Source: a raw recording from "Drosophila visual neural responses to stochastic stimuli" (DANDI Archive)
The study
The authors alter ion channel expression in single cell types of the fly's motion-detection circuit and ask how the timing of excitatory and inhibitory inputs relates to the speed tuning of the direction-selective T4 (light-edge) and T5 (dark-edge) cells. Mi1 is one of the excitatory medulla inputs to T4.

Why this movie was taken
It is one of many recordings of visual responses; this one is a control, with no manipulation listed (Mi1_GC6f), female. Others in the set have slowpoke potassium channel overexpression or RNAi against the glutamate-gated chloride channel in Mi1. A living fly's optic lobe is imaged by two-photon microscopy (930 nm excitation). Mi1 neurons carry GCaMP6f, brighter when calcium rises. Single greyscale fluorescence panel; no labels name individual structures. The clip runs 0 to 59.69 s (195 frames, about 0.31 s apart, each averaging 4 raw frames at a stated 13 Hz; the series header says 3 Hz, taken as an error), so faster changes are blurred. It is an excerpt (raw frames 1581-2360 of 10105), lightly smoothed, enlarged 2x, at fixed contrast. Stored frames appear already motion-corrected, which can leave black margins and jumps; bleaching is uncorrected. The session used visual stimuli, but what was shown during this clip, and when, is not stored. Uniform flicker or horizontal stripes are probably stray stimulus light. Scale and orientation are unknown; the clip was not chosen for its content and may be uneventful.

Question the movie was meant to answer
How does calcium in unmanipulated Mi1 neurons behave over time during a visual stimulation session, for comparison with Mi1 neurons whose channels are altered?

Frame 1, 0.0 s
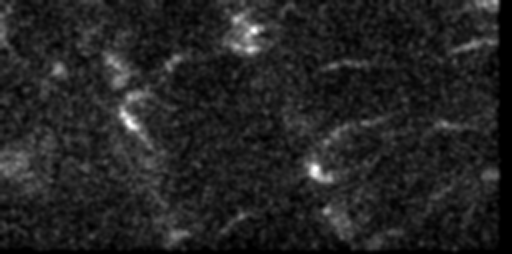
Mi1 neurons carry brightness-increase (ON) signals through the fly's medulla. From other work, each visual column holds one Mi1, with a cell body in the outer cortex and a neurite running inward that receives L1 input in layers M1 and M5 and has its output in M9-10. Light hyperpolarises photoreceptors' target L1, which then releases less glutamate onto inhibitory GluClα channels, so Mi1 depolarises, calcium enters, and it excites T4, probably with acetylcholine (PMC5435463). This is not the only route: GABA acting through Rdl also shapes ON responses, and Mi1 kept its flash responses when GluClα was removed from Mi1 alone (PMC6845231). Whether GluClα RNAi or BK channel (slowpoke) overexpression changes Mi1 calcium is therefore an open test, and this control supplies the reference.

The optical section catches pieces of many Mi1 cells. Brighter, knotted pieces, including a bent process, a compact patch and a swelling, lie in two slanting rows, with thin neurites between and beyond them. The rows are probably two of the arbor layers and the thin neurites the cells' column-spanning trunks, though the layers cannot be named from one frame. GCaMP6f differences here may reflect local calcium, indicator content, neurite thickness or focus, so this is a starting level, not a response.

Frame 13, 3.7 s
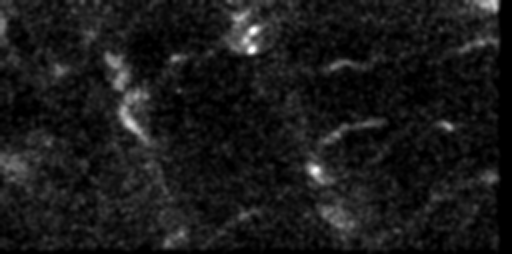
The Mi1 neurons may be starting a small calcium rise. The two puncta of the compact patch and a bright arbor or process at the corner of the field brighten from about 0.9 s and are highest near 3.1 s, and a thin neurite beyond the patch gains too. The rise is uneven: the bent process and the far swelling stay within their own flicker. Only three frames precede it, so slight settling of the brain into focus could add to it.

The tissue between the neurites, which carries little label, jumps up and down as a whole during these seconds. This is probably stray light from a display whose brightness is changing, so the fly may be watching a fluctuating stimulus. From other work, Mi1 answers a light step with a transient calcium rise that settles to a plateau (PMC13211874), so a modest, lasting elevation under such a stimulus would be plausible. Brief swings in the outline of single neurites, such as the bent process's hook, are probably mostly photon noise with a little movement.

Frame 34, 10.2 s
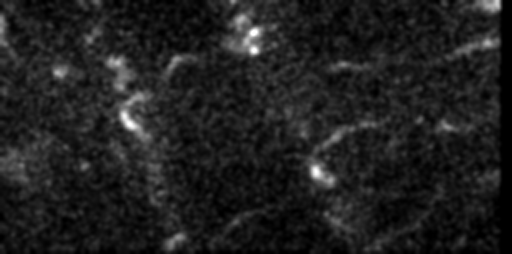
Mi1 calcium falls back and then stays low. The puncta and the corner structure lose their gain by about 5 s and remain flat until about 9.8 s, while the bent process and the far swelling barely change. Their quiet level is a little above the very first frames, so part of the early rise may have been focus.

The unlabelled tissue changes character at the same time: its moment-to-moment flicker stops near 5 s and gives way to a steady level with regular fine stripes. If both are stray display light, the display went from fluctuating to constant, and Mi1 calcium dropped when the fluctuation ended. By 10.2 s the flicker is returning and the puncta are edging up again.

The stretches of neurite that come and go, including the hook, the short curved neurite and the long thin ones, change little on average. Such thin processes carry few photons per frame, so much of this is sampling noise rather than calcium or movement.

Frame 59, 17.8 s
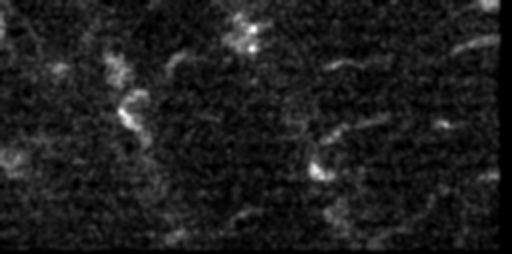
Mi1 calcium rises in several places together and holds for about five seconds. From 10.2 to 14.8 s the corner structure, the two puncta and the thin neurite beyond the compact patch average about a third above their preceding quiet level, and the haze between patch and swelling brightens too. All of them drop by 15.1-15.4 s. The bent process and far swelling change only slightly, so the response is strong in some parts of the Mi1 array and weak in others. A labelled patch in the deep tissue that should share any general brightness change does not rise.

The unlabelled tissue again flickers during the rise, then turns steady and striped after about 15 s. The simplest reading is that a fluctuating stimulus drives Mi1 and a constant screen does not; the stripes mark the quiet half, not a missed stimulus.

The two puncta, sometimes joined by a hooked strand, are probably varicosities or parts of one folded neurite in the compact patch. A thread at 16.6 s hints that the short curved neurite runs to this patch.

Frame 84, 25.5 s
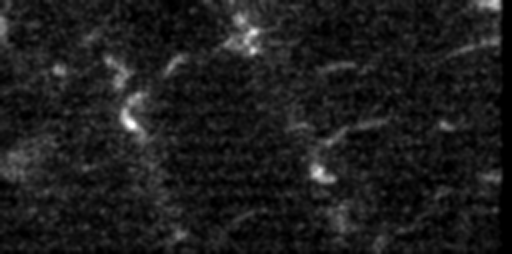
Mi1 calcium rises a further time and falls again, with the timing of the previous rise. The same structures lead: the corner, the puncta and the thin neurite climb between 20.3 and 21.8 s, stay about a third above the quiet level until 24.9 s, and are back down by 25.2-25.5 s. The haze between patch and swelling follows them. Roughly ten seconds separate the two rises, and the background flickers during this one and becomes evenly striped as it ends, so the calcium is probably following a repeating stimulus of about five seconds on and five off.

The bent process, the folded strand beside it and the far swelling change by only a few per cent. Their cells may look at parts of the scene with less effective contrast, or their higher resting signal may leave a smaller fractional change.

By 25.5 s a thread again runs from the compact patch toward the short curved neurite, strengthening the hint that they belong to one cell.

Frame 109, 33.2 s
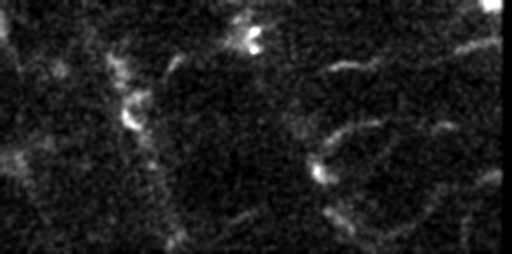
Mi1 calcium stays low until about 30.2 s and then rises on schedule in the same places. Between 30.5 and 33.2 s the corner structure, the two puncta and the thin neurite average about a third above the quiet level, and 33.2 s is one of their highest samples. The corner gains most. This is the third strong rise at ten-second spacing, so a shift of plane, which has no reason to keep that rhythm, is an unlikely main cause.

The bent process and far swelling are also somewhat above their usual level at 33.2 s, hinting that they take part weakly. The unlabelled tissue is steady and striped while calcium is low and flickers again as it rises, as expected if a fluctuating stimulus has restarted.

The short curved neurite sends a thread toward the bent process's hook at 28.0 and 30.8 s and toward the compact patch at 29.5 s. It may be a trunk joining the two rows of arbors, although overlapping neighbours could look the same.

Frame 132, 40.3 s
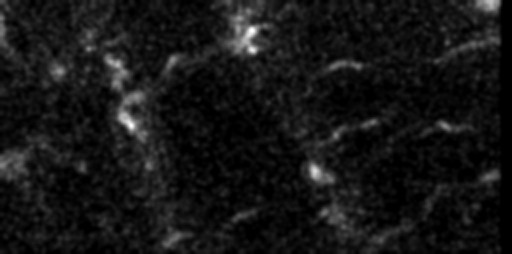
Mi1 calcium completes its rise and then relaxes. The corner, puncta and thin neurite stay high until about 35 s, fall to the quiet level by 36.3 s, and remain there until about 39.4 s. A slight upturn at 39.7-40.3 s may be the next rise beginning. The fall is shared and is not local dimming: the same structures that rose together go down together, while the bent process loses only a few per cent.

Regular stripes occupy the background during the quiet stretch, so the stripes again go with low Mi1 calcium and probably with a constant screen.

The short curved neurite joins the compact patch by a thin strand at 34.5 s, and at 35.7 s an almost unbroken thread runs from the patch through it to the bent process. This favours one Mi1 trunk passing from one arbor row to the other. The thread's fading at 36.9 s and partial return at 40.3 s probably reflect low photon counts in a thin neurite more than any real break.

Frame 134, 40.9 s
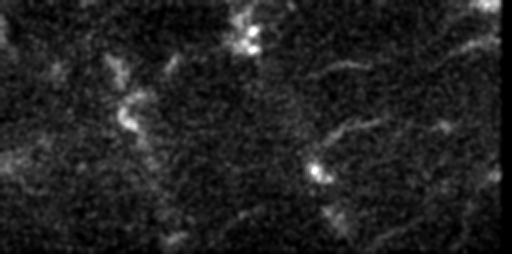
Mi1 calcium shows at most the first part of a new rise over these 0.6 s. The lower punctum and the corner structure brighten by about a fifth between 40.3 and 40.9 s, but the upper punctum barely changes and the thin neurite dims, so three noisy samples cannot establish a response.

The background tells more about the stimulus. The unlabelled tissue is unusually dark at 40.3 s, normal at 40.6 s and unusually bright at 40.9 s, a swing of nearly threefold that reaches across the field. That is too uniform for GCaMP6f in scattered neurites and is probably stray light from the display, so the fluctuating stimulus seems to have resumed. Part of the apparent gain in each neurite is this added light. From other work, Mi1 depolarises quickly to brightening, but GCaMP6f and averaging would smooth a reply to a single swing; calcium is more readable as an average over the whole stimulus period.

The short curved neurite's threads fade at 40.9 s, which the raised background alone could explain.

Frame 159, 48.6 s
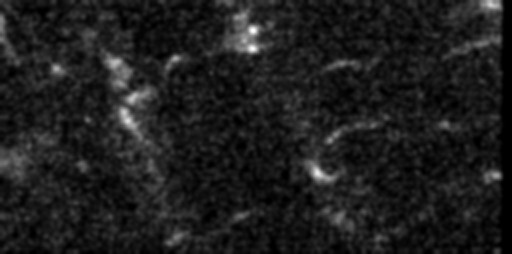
Mi1 calcium rises again under the fluctuating display and then clears. From 40.9 to 44.6 s the corner, puncta and thin neurite average about a third above the level that follows, with the highest sample at 43.7 s, and they fall together by about 45 s. The puncta give one of their strongest rises, roughly a third, and the far swelling joins with about a tenth. The bent process and folded strand stay nearly level. The background flickers during the rise and is steady and striped during the quiet that lasts to 48.6 s.

The labelled neurites suggest a layered layout. Haze from the compact patch to the swelling forms one slanting row, and the folded strand, bent process and its faint tail form a second, roughly parallel row. Thin neurites run across these rows rather than along them. The rows are therefore probably two Mi1 arbor layers cut across several columns, and the short curved neurite probably a trunk between them. The hook's split from its stem at 48.6 s is a single-frame change and says little about calcium.

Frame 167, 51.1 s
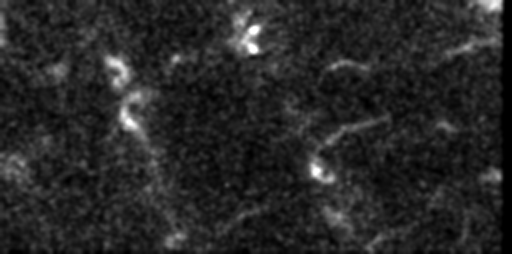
Mi1 calcium leaves its quiet level and begins another shared rise. The corner, puncta and thin neurite are low until about 49.5 s, lift at 49.8-50.2 s, and by 50.8-51.1 s are about 37% above the quiet level. The gain at 50.8 s comes while the unlabelled tissue is very dark, so added stray light cannot explain it. That dark moment, followed at once by a brighter one, shows that the display is probably fluctuating again, ten seconds after the last time it started.

The response may be wider this time: the folded strand is clearly brighter at 51.1 s, and the bent process and far swelling are each about a tenth above their usual level. These two rows of arbors would both be expected to rise if ON input depolarises whole Mi1 cells. The bent process's hook is whole again by 48.9 s, so its split was momentary and not a lasting change in the neurite.

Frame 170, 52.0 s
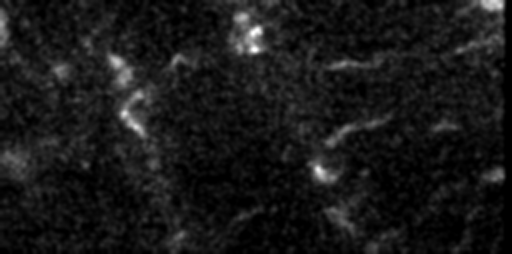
Mi1 calcium stays raised. Across 51.4, 51.7 and 52.0 s the corner, puncta and thin neurite remain about a third above the quiet level seen before 49.5 s, even though single structures move up and down between samples. The corner dips at 51.7 s and the bent process is back near its usual level by 52.0 s, but the thin neurite is at its brightest then and the puncta are still elevated. Unequal steps of this size are within frame-to-frame noise, so they do not mark the end of the response.

A plateau lasting more than a second fits continuing drive. From other work, Mi1 calcium holds a plateau during a maintained ON flash (PMC13211874); here the drive is probably a fluctuating display, since the background keeps swinging and is dark again at 52.0 s. The folded strand appears as two lumps and the bent process looks angular at 52.0 s, changes too brief to attribute to calcium. The short curved neurite still points toward both the hook and the puncta without a continuous link.

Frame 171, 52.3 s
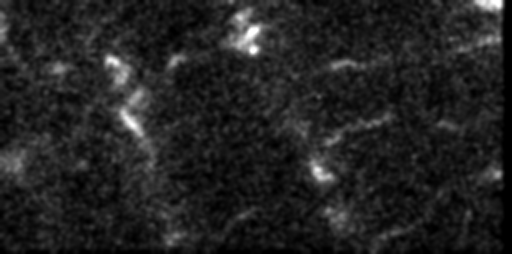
Mi1 calcium remains in its raised state. In this 0.3 s step the average of the corner, puncta and thin neurite is still well above the quiet level, and the corner, bent process and folded strand are brighter than at 52.0 s. The background brightens too, but the gains remain once it is allowed for, and a single sample cannot show whether they are a fresh response to a bright moment of the display or noise on the plateau.

The bent process's stem brightens into a straight rod while its hook looks detached. Calcium confined to the stem could brighten it but would not detach the hook, so photon noise or slight movement probably alters its outline. The two lumps of the strand rejoin at the same moment. These redrawn outlines do not argue against the calcium rise, which rests on several structures staying bright together over successive samples.

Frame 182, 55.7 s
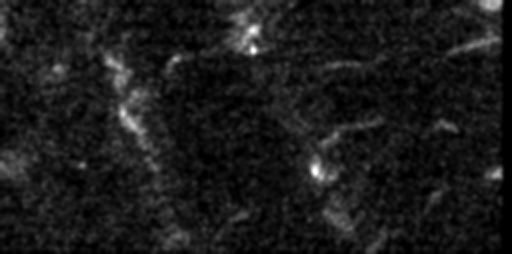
Mi1 calcium holds its plateau and then falls. The corner, puncta and thin neurite stay about 40% above their earlier quiet level on average until 54.8 s, and by 55.7 s they are close to that level. The folded strand remains raised through the plateau and then dims, so this time the response clearly includes the second arbor row. The bent process falls slightly with them, while the far swelling hardly changes. The shared fall over about a second fits calcium being cleared once the drive stops.

The background again supports that reading: its flicker ends and fine stripes appear at about 55.1 s, just as calcium drops. The stripes therefore go with the end of the response, probably because the display has become constant.

The bent process's faint tail continues the strand's row toward a distant spot, parallel to the haze between patch and swelling, as expected of two arbor layers. The short curved neurite lies across the gap between them, which favours a trunk over a side branch.

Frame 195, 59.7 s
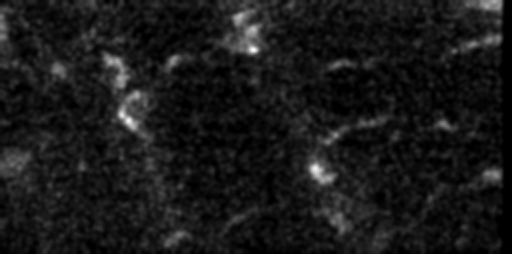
Mi1 calcium stays at its quiet level to the end of the clip. The corner, puncta, thin neurite and folded strand are all below their values of a few seconds earlier and show no shared rise from 56 to 59.7 s. The background is steady and finely striped, so the display is probably constant and Mi1 has little ON input to follow. This closes the sixth ten-second cycle, each with raised calcium in its first half and low calcium in its second.

The far swelling keeps its bright core through this quiet stretch, so its brightness is mostly a matter of resting signal, indicator content or thickness rather than a response. The bent process's hook and the strand joining the two puncta still change outline from sample to sample without a trend.

The two slanting rows and the short curved neurite crossing between them persist, as expected of arbor layers with a trunk passing through. Mi1 cells in this section thus respond repeatedly but unequally, and averaging the six cycles shows this far better than any single frame.

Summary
Mi1 neurons pass ON signals to T4. From other work, light reduces L1's glutamate release, which relieves GluClα inhibition of Mi1; GABA acting through Rdl also contributes (PMC6845231). Mi1 then depolarises, calcium enters, and it excites T4, probably with acetylcholine. GCaMP6f reports the calcium step.

Over this minute Mi1 calcium rose and fell six times, once every 10 s. It was high at about 0-5, 10-15, 20-25, 30-35, 40-45 and 50-55 s and low in between. On average the structure at the corner of the field rose by about 41%, a thin neurite beyond the compact patch by 32% and the two puncta by 23%; each rose in all six cycles, least in the first. The far swelling (about 7%), the folded strand (6%, most of it in the last cycle) and the bent process (3%) changed little. The quiet level showed no clear bleaching.

The unlabelled tissue flickered during each calcium-high half and was steady with regular stripes during each low half. This is probably stray display light, so a fluctuating stimulus seems to have alternated with a constant screen. Single frames hide the calcium rhythm because noise and changing outlines are as large as the rises.

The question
The movie answers the question in part. Unmanipulated Mi1 calcium rises within about a second or two of the presumed stimulus onset, stays raised for most of five seconds, and falls within about a second when the flicker ends; 10.2-17.8, 42-48 and 49-56 s show this best. Focus movement is an unlikely cause: sharpness and outlines are nearly the same in high and low halves, shifts are well under a pixel, and labelled spots in the deep tissue stay flat. It cannot be fully excluded without a calcium-insensitive marker. The movie does not show what was displayed, nor how Mi1 follows individual light changes, because sampling is slow and stray light enters every frame. One clip of a GluClα-RNAi fly from the same set also shows a 10 s rhythm, so responses are not abolished there, in line with earlier work on Mi1-specific GluClα loss; but single clips cannot compare sizes or timing. Stimulus-aligned averages over many flies are needed.

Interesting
First, the stray light appears to report the stimulus, giving timing that was not stored. I am fairly confident of the on/off blocks, because six cycles agree. The stored stimulus log or a photodiode trace would test it.

Second, Mi1 structures respond very unequally. The responsive columns may look at a part of the screen with more contrast, or the bright, weakly responding structures may simply have more resting indicator. I slightly favour the first, since a thin, dim trunk responds strongly as well as the bright puncta. Mapping receptive fields and co-expressing a red reference protein would separate the two.

Third, the labelled pieces form two parallel slanting rows crossed by thin neurites, as in other control flies of the set. The rows are probably two Mi1 arbor layers, perhaps M5 and M9-10, and the short curved neurite, nearly continuous with both rows at 35.7 s, is probably a column's trunk rather than a side branch. I am fairly confident of the rows being layers and less so of their names. A z-stack with a neuropil stain, or tracing single labelled cells, would settle it.

